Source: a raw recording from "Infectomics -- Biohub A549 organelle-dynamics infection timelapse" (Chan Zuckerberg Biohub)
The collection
Live A549 human lung adenocarcinoma cells carrying fluorescent reporters are imaged in 3D over time on Mantis, a combined label-free and light-sheet microscope, to follow organelle dynamics with and without flavivirus infection. With this marker there are 30 Zika fields (five wells) and 6 uninfected fields (one well). Fields of one well can overlap, so they are not independent replicates.
What is filmed: cells given Zika virus at MOI 5. Left, fluorescence: green is G3BP1, a cytosolic protein that gathers in stress granules; magenta is pAL17, a viral infection reporter. The record does not describe its design; from general knowledge, such sensors are anchored in the endoplasmic reticulum and move into the nucleus once cut by the viral protease. Right, label-free phase of the same field, one plane. 55 frames, 30 min apart, from 3 to 30 h after infection (taking the archive's 'hours post perturbation' as the first frame); 0.227 µm per pixel. Fluorescence is a projection that may not span the cells' whole depth, with fixed contrast and gamma 0.7; the brightest parts can saturate. Bleaching, drift and focus are uncorrected. The field was not chosen for its content.

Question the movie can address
Do the distribution of G3BP1, the location of the reporter, and cell shape or number change over this period, and if so when and in which cells?

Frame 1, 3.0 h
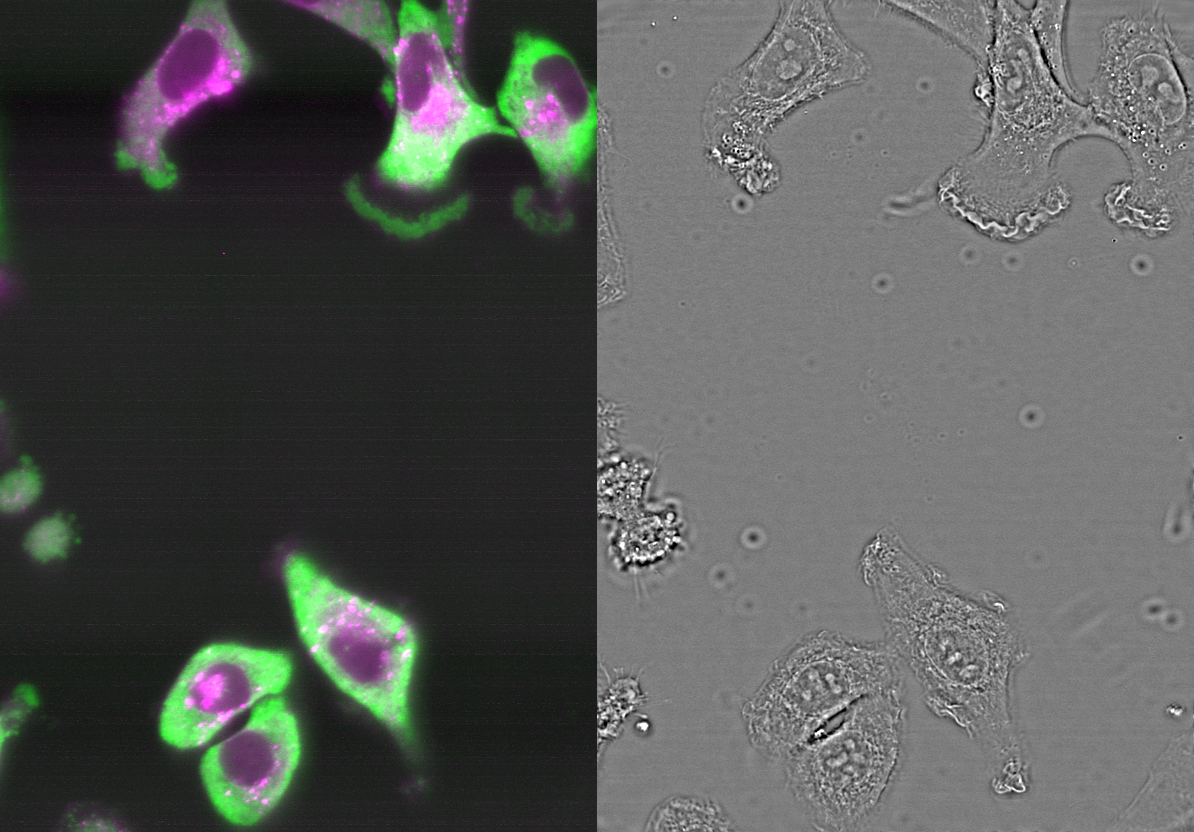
These A549 lung epithelial cells have taken on Zika virus three hours ago and still look largely undisturbed. G3BP1 is an RNA-binding protein that normally stays dissolved in the cytosol. When translation initiation stalls and mRNA is released from ribosomes, it condenses with that RNA into stress granules. Flaviviruses replicate on remodelled ER, and in other work Zika often blunts granule assembly, so G3BP1 could stay diffuse even during infection. The pAL17 reporter probably sits on the ER until viral protease frees it to enter the nucleus.

G3BP1 now fills the cytoplasm smoothly and is excluded from nuclei, with no clear granules, so no strong stress response is visible. Reporter gathers in bright perinuclear clumps and puncta, perhaps ER, Golgi or lysosomal pools, with a weaker signal over the nuclei. At this hour little viral protease is expected, so I take that nuclear signal as a baseline, possibly leak or out-of-focus light, rather than proof of cleavage. Expression varies: the upper-left cell carries little G3BP1.

Several upper cells extend ruffled lamellipodia into open space, a sign of active actin. Two lower cells lie side by side, possibly recent daughters. Rounded, rough-surfaced cells at the left edge may be sick, dying or poorly attached, too early to blame on replication.

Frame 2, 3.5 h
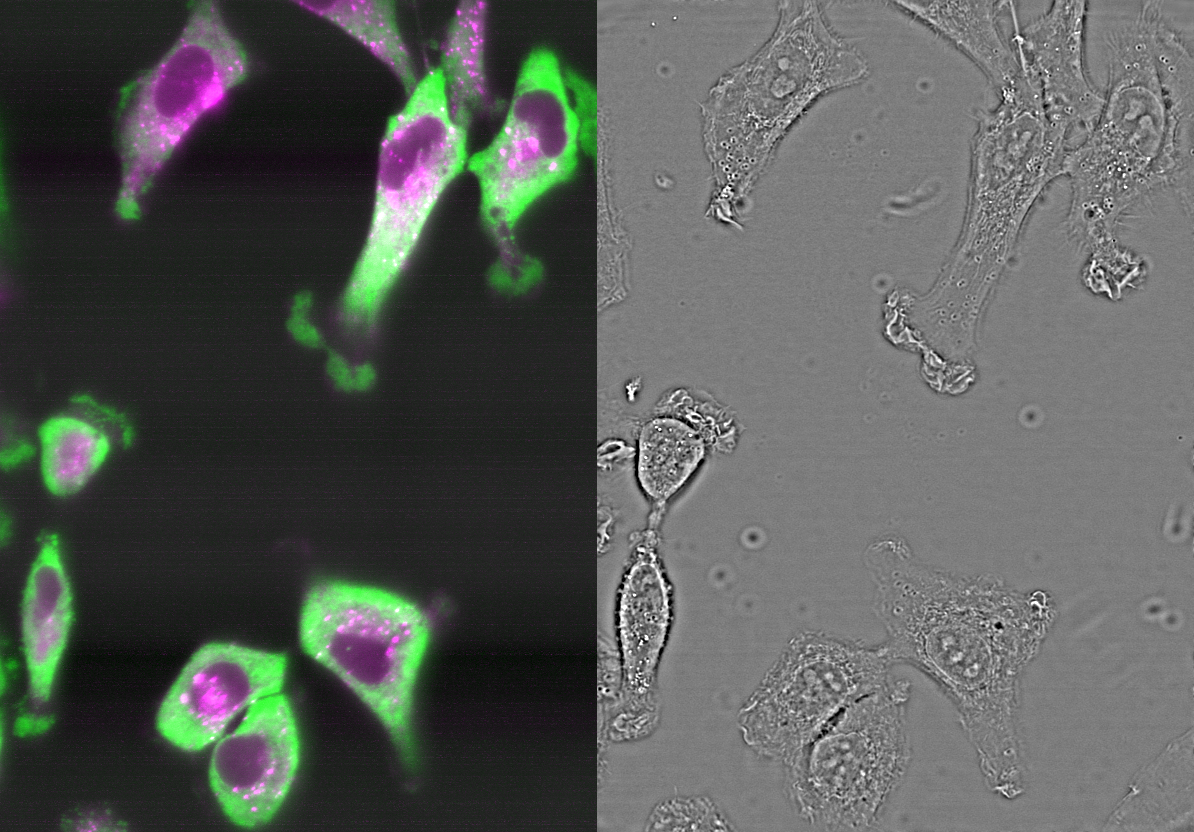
The cells are spending this half hour on migration and spreading, with no visible sign of a viral effect. The upper central cell crawls into open space: its front advances by about a cell length, its body narrows behind it and its nucleus follows. The broad lamellipodium has become two ruffling lobes, probably because actin assembly now persists at two sites along the front. G3BP1 marks these ruffles but is faint in the lamella behind them, most simply because the lamella is very thin and holds little cytosol.

I called the rounded cells at the left edge possibly sick; that now looks wrong. They have separated and remain joined by a thin strand. One has elongated while the other ruffles, so they are probably daughters respreading after division.

G3BP1 stays diffuse. The pale spots in the migrating cell coincide with reporter puncta, so they are not evidence of stress granules. Reporter remains mainly perinuclear, with no clear nuclear gain.

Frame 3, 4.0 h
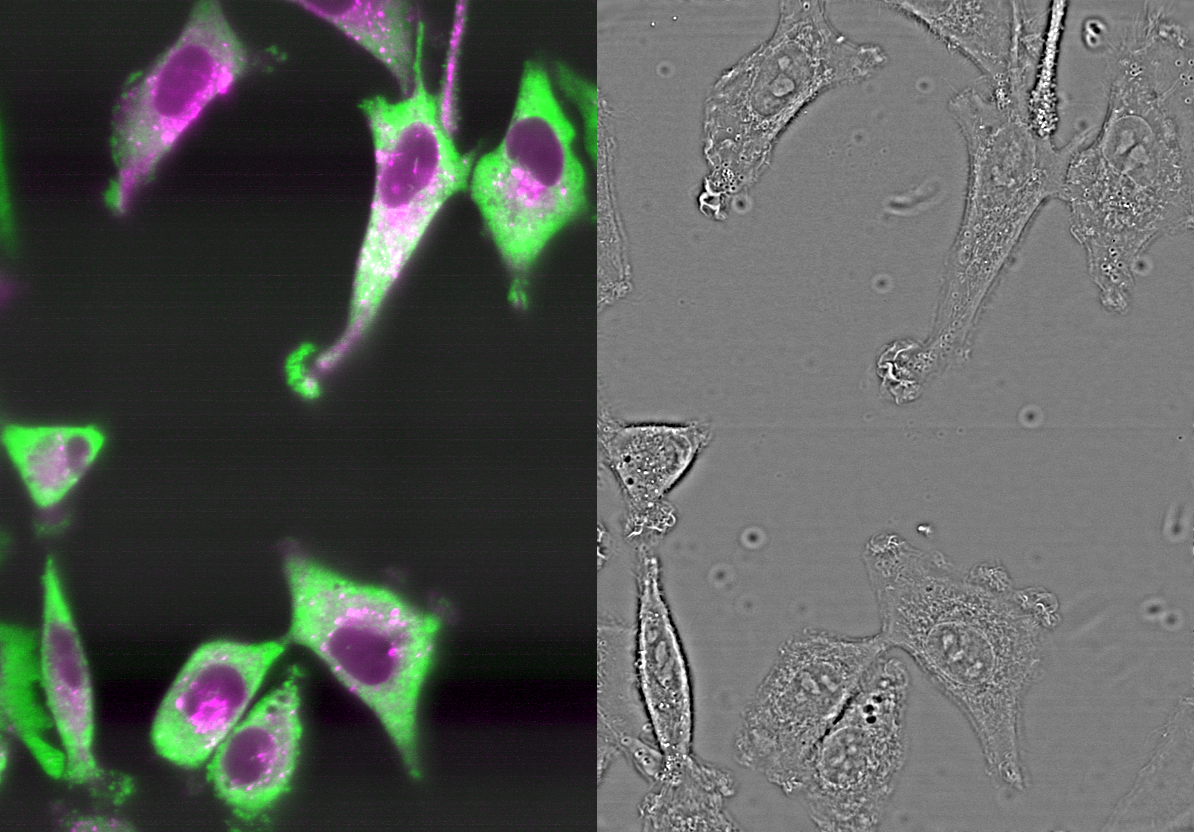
The cells are still remodelling their shape, and nothing yet looks viral. In the upper central cell, one of the two competing front lobes has been withdrawn and the other keeps ruffling at the end of a narrowed neck. The front barely advances, perhaps because the lobes compete for limited actin or membrane tension. Its neighbour to the right has also pulled back its ruffling lobe, while a cell above has thinned to a rod, probably a retracting tail.

The upper of the two left-edge cells has reversed its ruffling: the outer side is now smooth and straight, and ruffles reach toward its presumed sister, which has become spindle-shaped. This fits respreading, though division itself was not seen.

One of the paired lower cells has developed round vacuoles that exclude G3BP1 beside a newly ragged edge. Macropinosomes from ruffling seem likelier than virus-induced vacuolation this early. G3BP1 otherwise stays diffuse, and reporter remains perinuclear, with no convincing nuclear gain.

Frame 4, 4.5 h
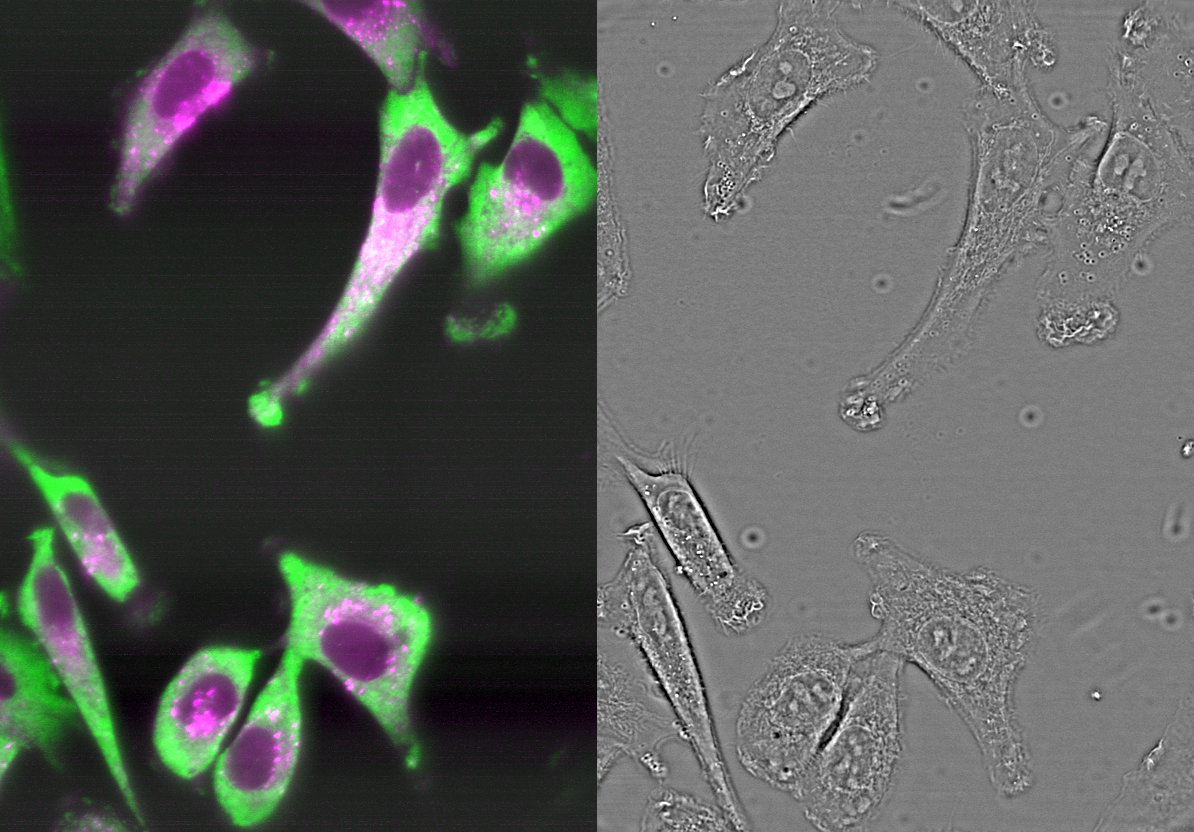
The cells remain vigorous and motile, and still nothing points to the virus. The upper of the two presumed sisters at the left edge has polarised: its triangular body is now a rod, with a ruffling front toward the lower cells and a drawn-out tail with thin retraction fibres behind. The other has shifted its nucleus the opposite way and trails a long tail, so the pair are sliding past each other.

The vacuoles in the right-hand cell of the lower pair have gone and its ragged edge has smoothed, as it stretches toward the neighbour above. This quick reversal favours transient macropinosomes over viral vacuolation. The upper-right cell has pushed out a thin lamella, with G3BP1 visible mainly in its ruffled rim. The rod-like process seen at the top earlier is gone, consistent with tail retraction.

G3BP1 stays diffuse; its bright knob at the central cell's front matches folded ruffles, not a granule. Reporter puncta ring some nuclei, without clear nuclear gain.

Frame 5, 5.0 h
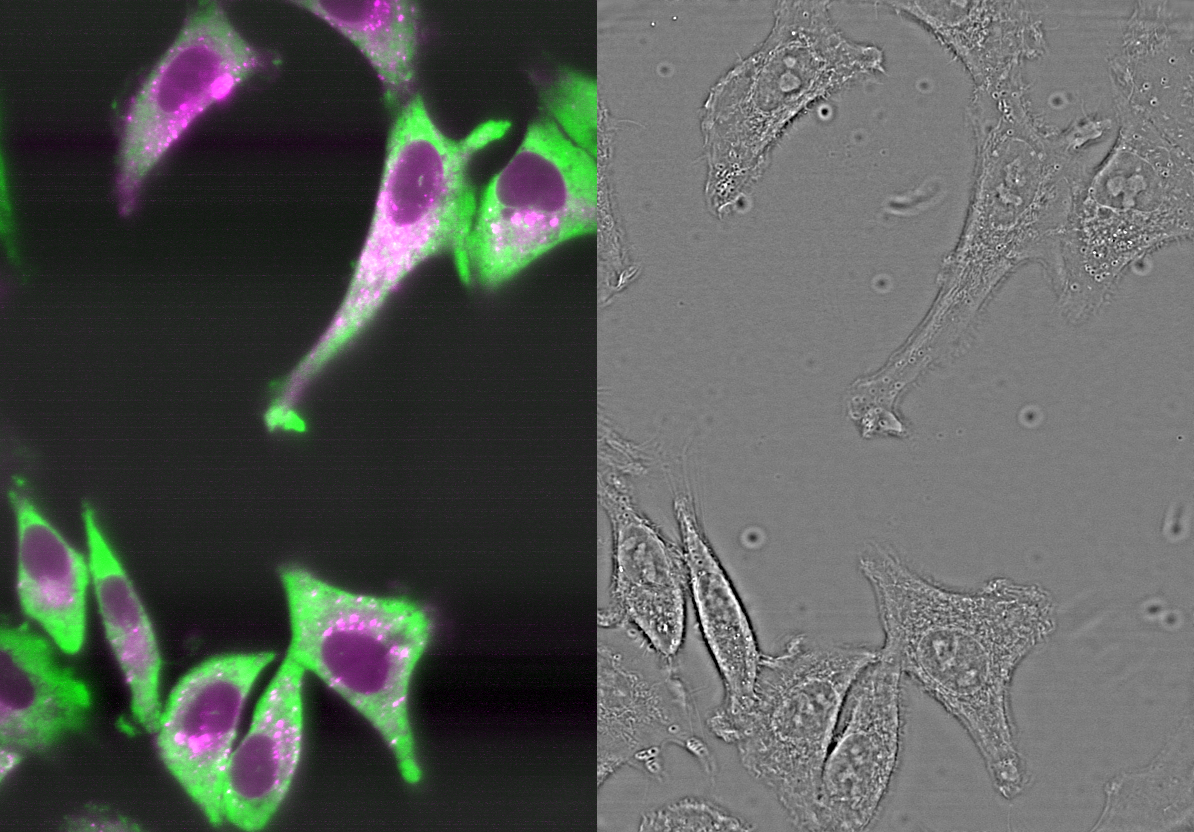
The cells are still repositioning vigorously, and contact now seems to shape where they go. The presumed sisters continue sliding past each other. The upper one drives its nucleus about 20 µm toward the lower pair, and its ruffling front now touches the left-hand cell of that pair. The other most likely withdraws its long tail by over 30 µm while extending a lamella the opposite way, as expected when rear adhesions release and actomyosin pulls the cell body in. I match the two by position and by the fibres left behind the first, so their identities are probable.

The upper-right cell withdraws its ruffled rim as it meets a thickened flank of the central cell, possibly contact inhibition. The central cell's front merely refolds, gaining little ground.

In the left-hand cell of the lower pair, the reporter clump that overlapped the nucleus now lies beside it. This suggests that it was cytoplasmic material above or below the nucleus, not imported reporter. Nuclear reporter shows no clear gain elsewhere, and G3BP1 stays diffuse.

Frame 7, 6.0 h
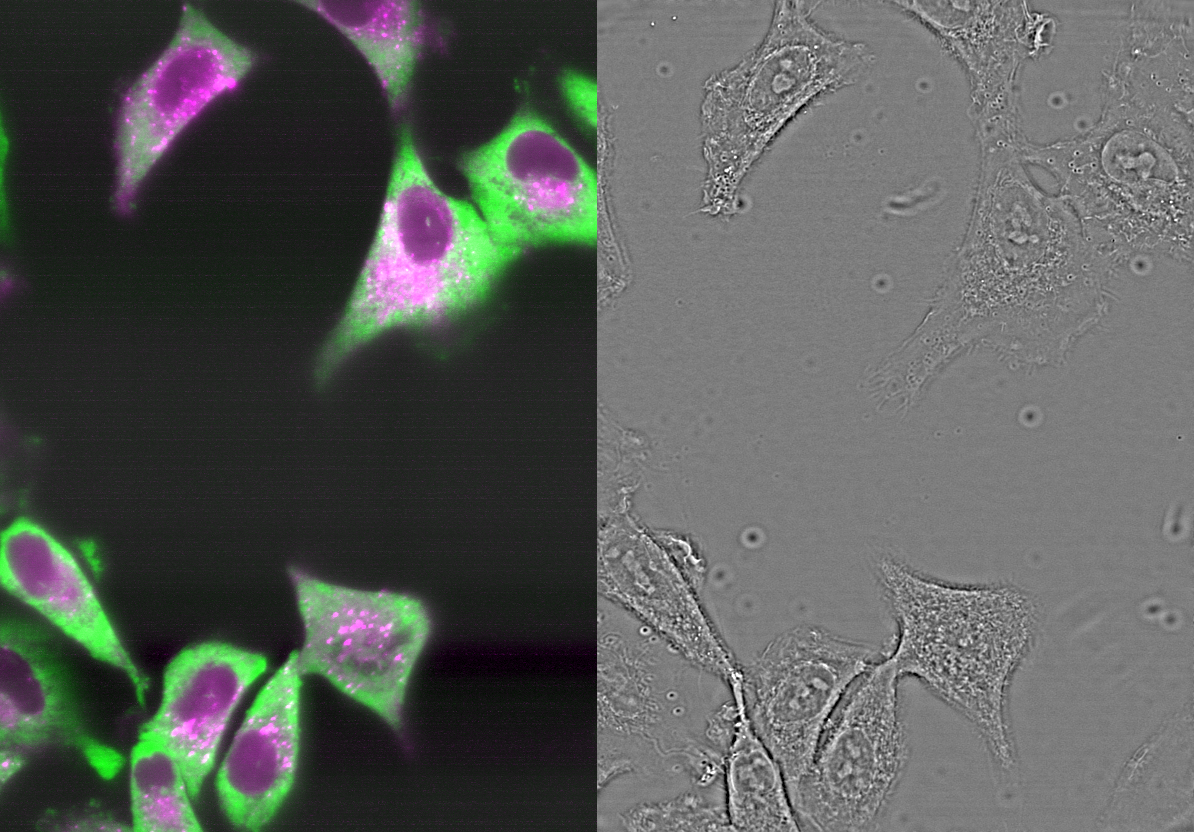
The clearest new event is in the four-cornered cell beside the lower pair, which has probably entered mitosis. Through 5.5 h its nucleus still excluded G3BP1. By 6.0 h that boundary has gone, G3BP1 is dimmer and mixed through the cell centre, reporter puncta are scattered across it, and phase no longer resolves nuclear rim or nucleoli. Nuclear envelope breakdown would let cytosol invade the nuclear space, so this should not be read as reporter import. The cell has not rounded, so membrane leakage in a dying cell remains possible; rounding and division would settle it.

The central cell redirects: its long front shrinks to a fading fan while a broad lamella opens on the flank that ruffled earlier, and its nucleus follows by about 9 µm. The upper presumed sister travels nearly 40 µm in the hour, squeezing past the left-hand cell of the lower pair, and the other sister's tail now trails toward it.

Elsewhere G3BP1 stays diffuse and nuclear reporter shows no clear gain.

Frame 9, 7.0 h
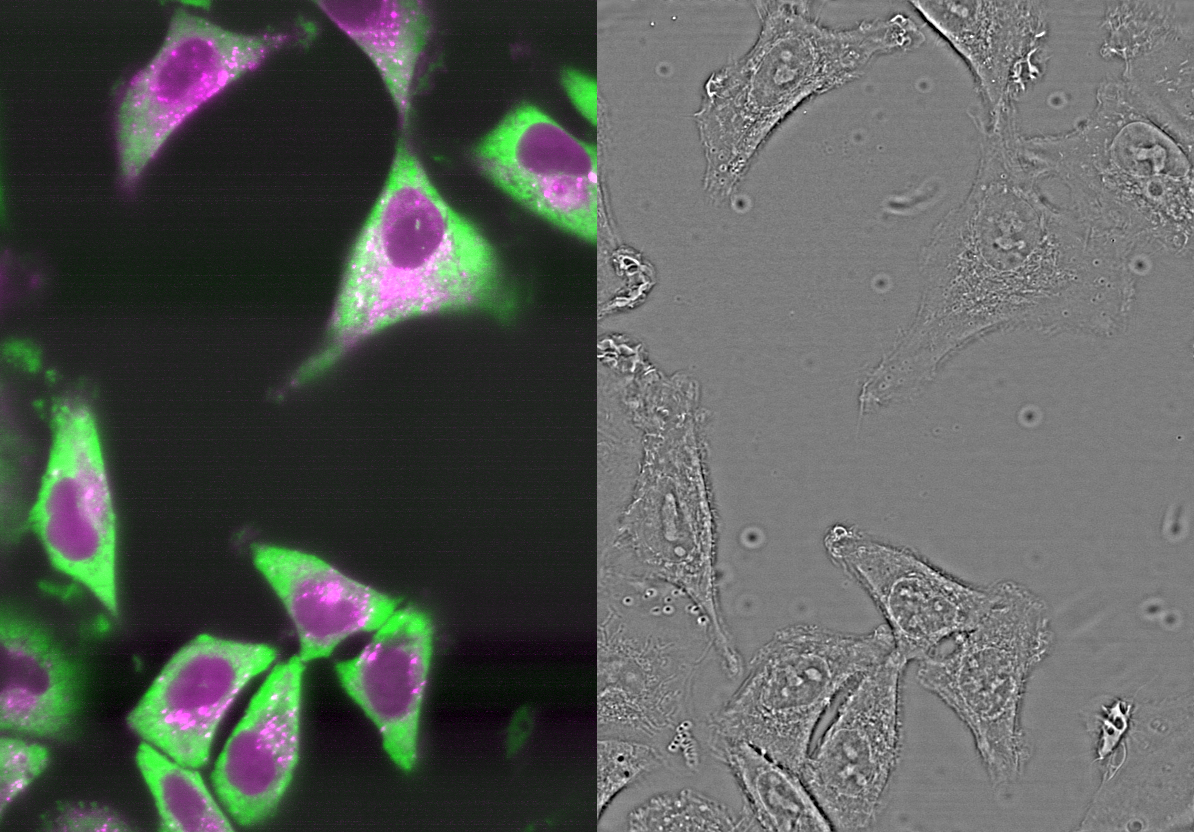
The four-cornered cell has divided, so its blurred nucleus at 6.0 h was mitotic envelope breakdown and not membrane leakage. By 6.5 h it had become two small round daughters joined by a thin bridge, with retraction fibres marking the mother's old footprint. By 7.0 h both have spread, and their re-formed nuclei exclude G3BP1 and show nucleoli again. From loss of the nuclear boundary to spread daughters took at most about 1.5 h, so any infection here has not blocked division.

Reporter puncta passed to both daughters and now surround their nuclei. The nuclei again carry the neighbours' faint baseline signal, which is no evidence of cleavage. G3BP1 brightens within half an hour, probably too fast for new synthesis; nuclear exclusion and changed cell height are likelier.

The tailed left-edge sister reverses, pulling its tail off the lower cells behind a ruffling front. Its nucleus is indented beside a reporter cluster, perhaps at the Golgi and centrosome. G3BP1 remains diffuse everywhere.

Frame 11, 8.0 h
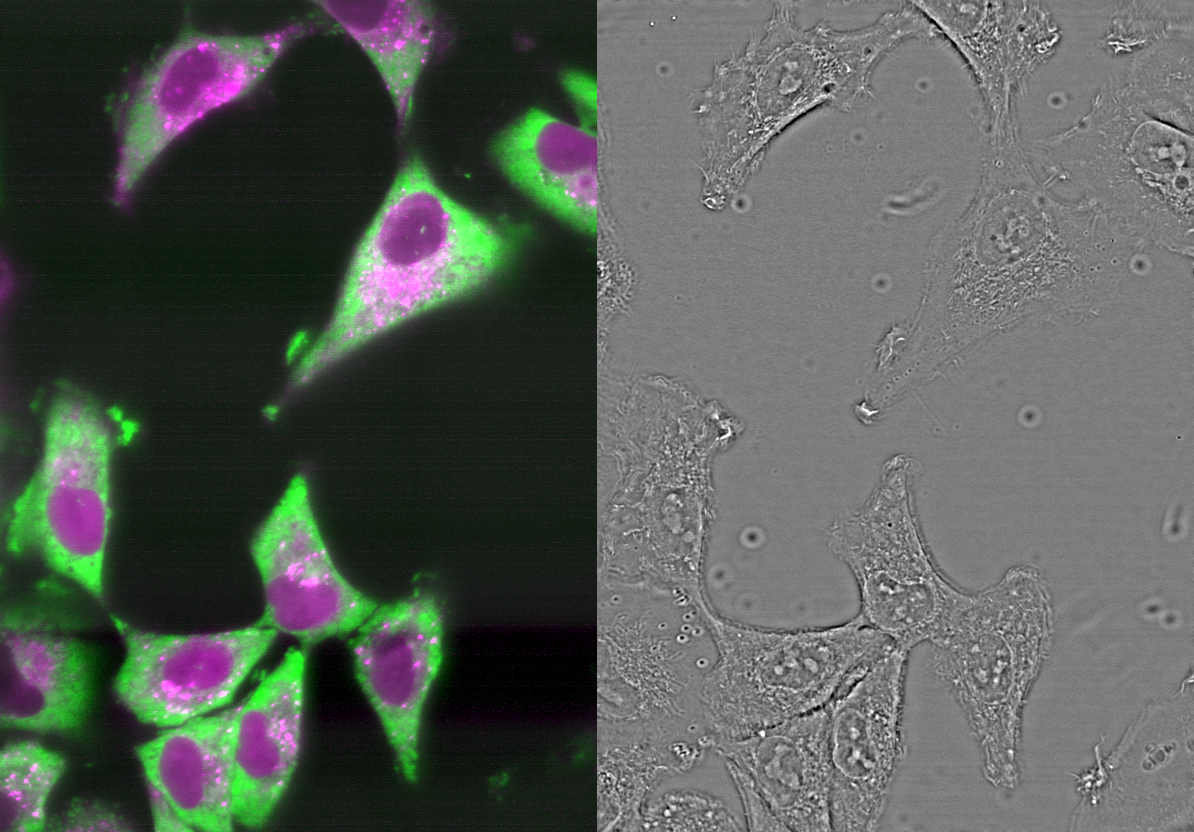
The two new daughters have moved from respreading to polarised migration, so recovery from division looks healthy. The upper daughter swings its leading end toward the open gap. At 7.5 h its front is broad and ruffled, with small vacuoles behind it that exclude G3BP1; by 8.0 h these are gone and the front has narrowed. That brief pairing of ruffles and vacuoles again suits macropinocytosis. Its reporter cluster now lies between nucleus and front, against a notch in the nucleus, probably marking a forward-placed Golgi and centrosome. The other daughter lengthens the opposite way but stays in contact with its sister.

The left-hand cell of the lower pair reaches the left-edge sister's tail and stretches between it and the upper daughter, with a smooth concave edge suggesting tension. In the left-edge sister, the nuclear indentation relaxes although the reporter cluster stays nearby.

G3BP1 brightens locally in folded ruffles, including those at the left-edge sister's front, but forms no clear granules. Nuclear reporter shows no convincing gain.

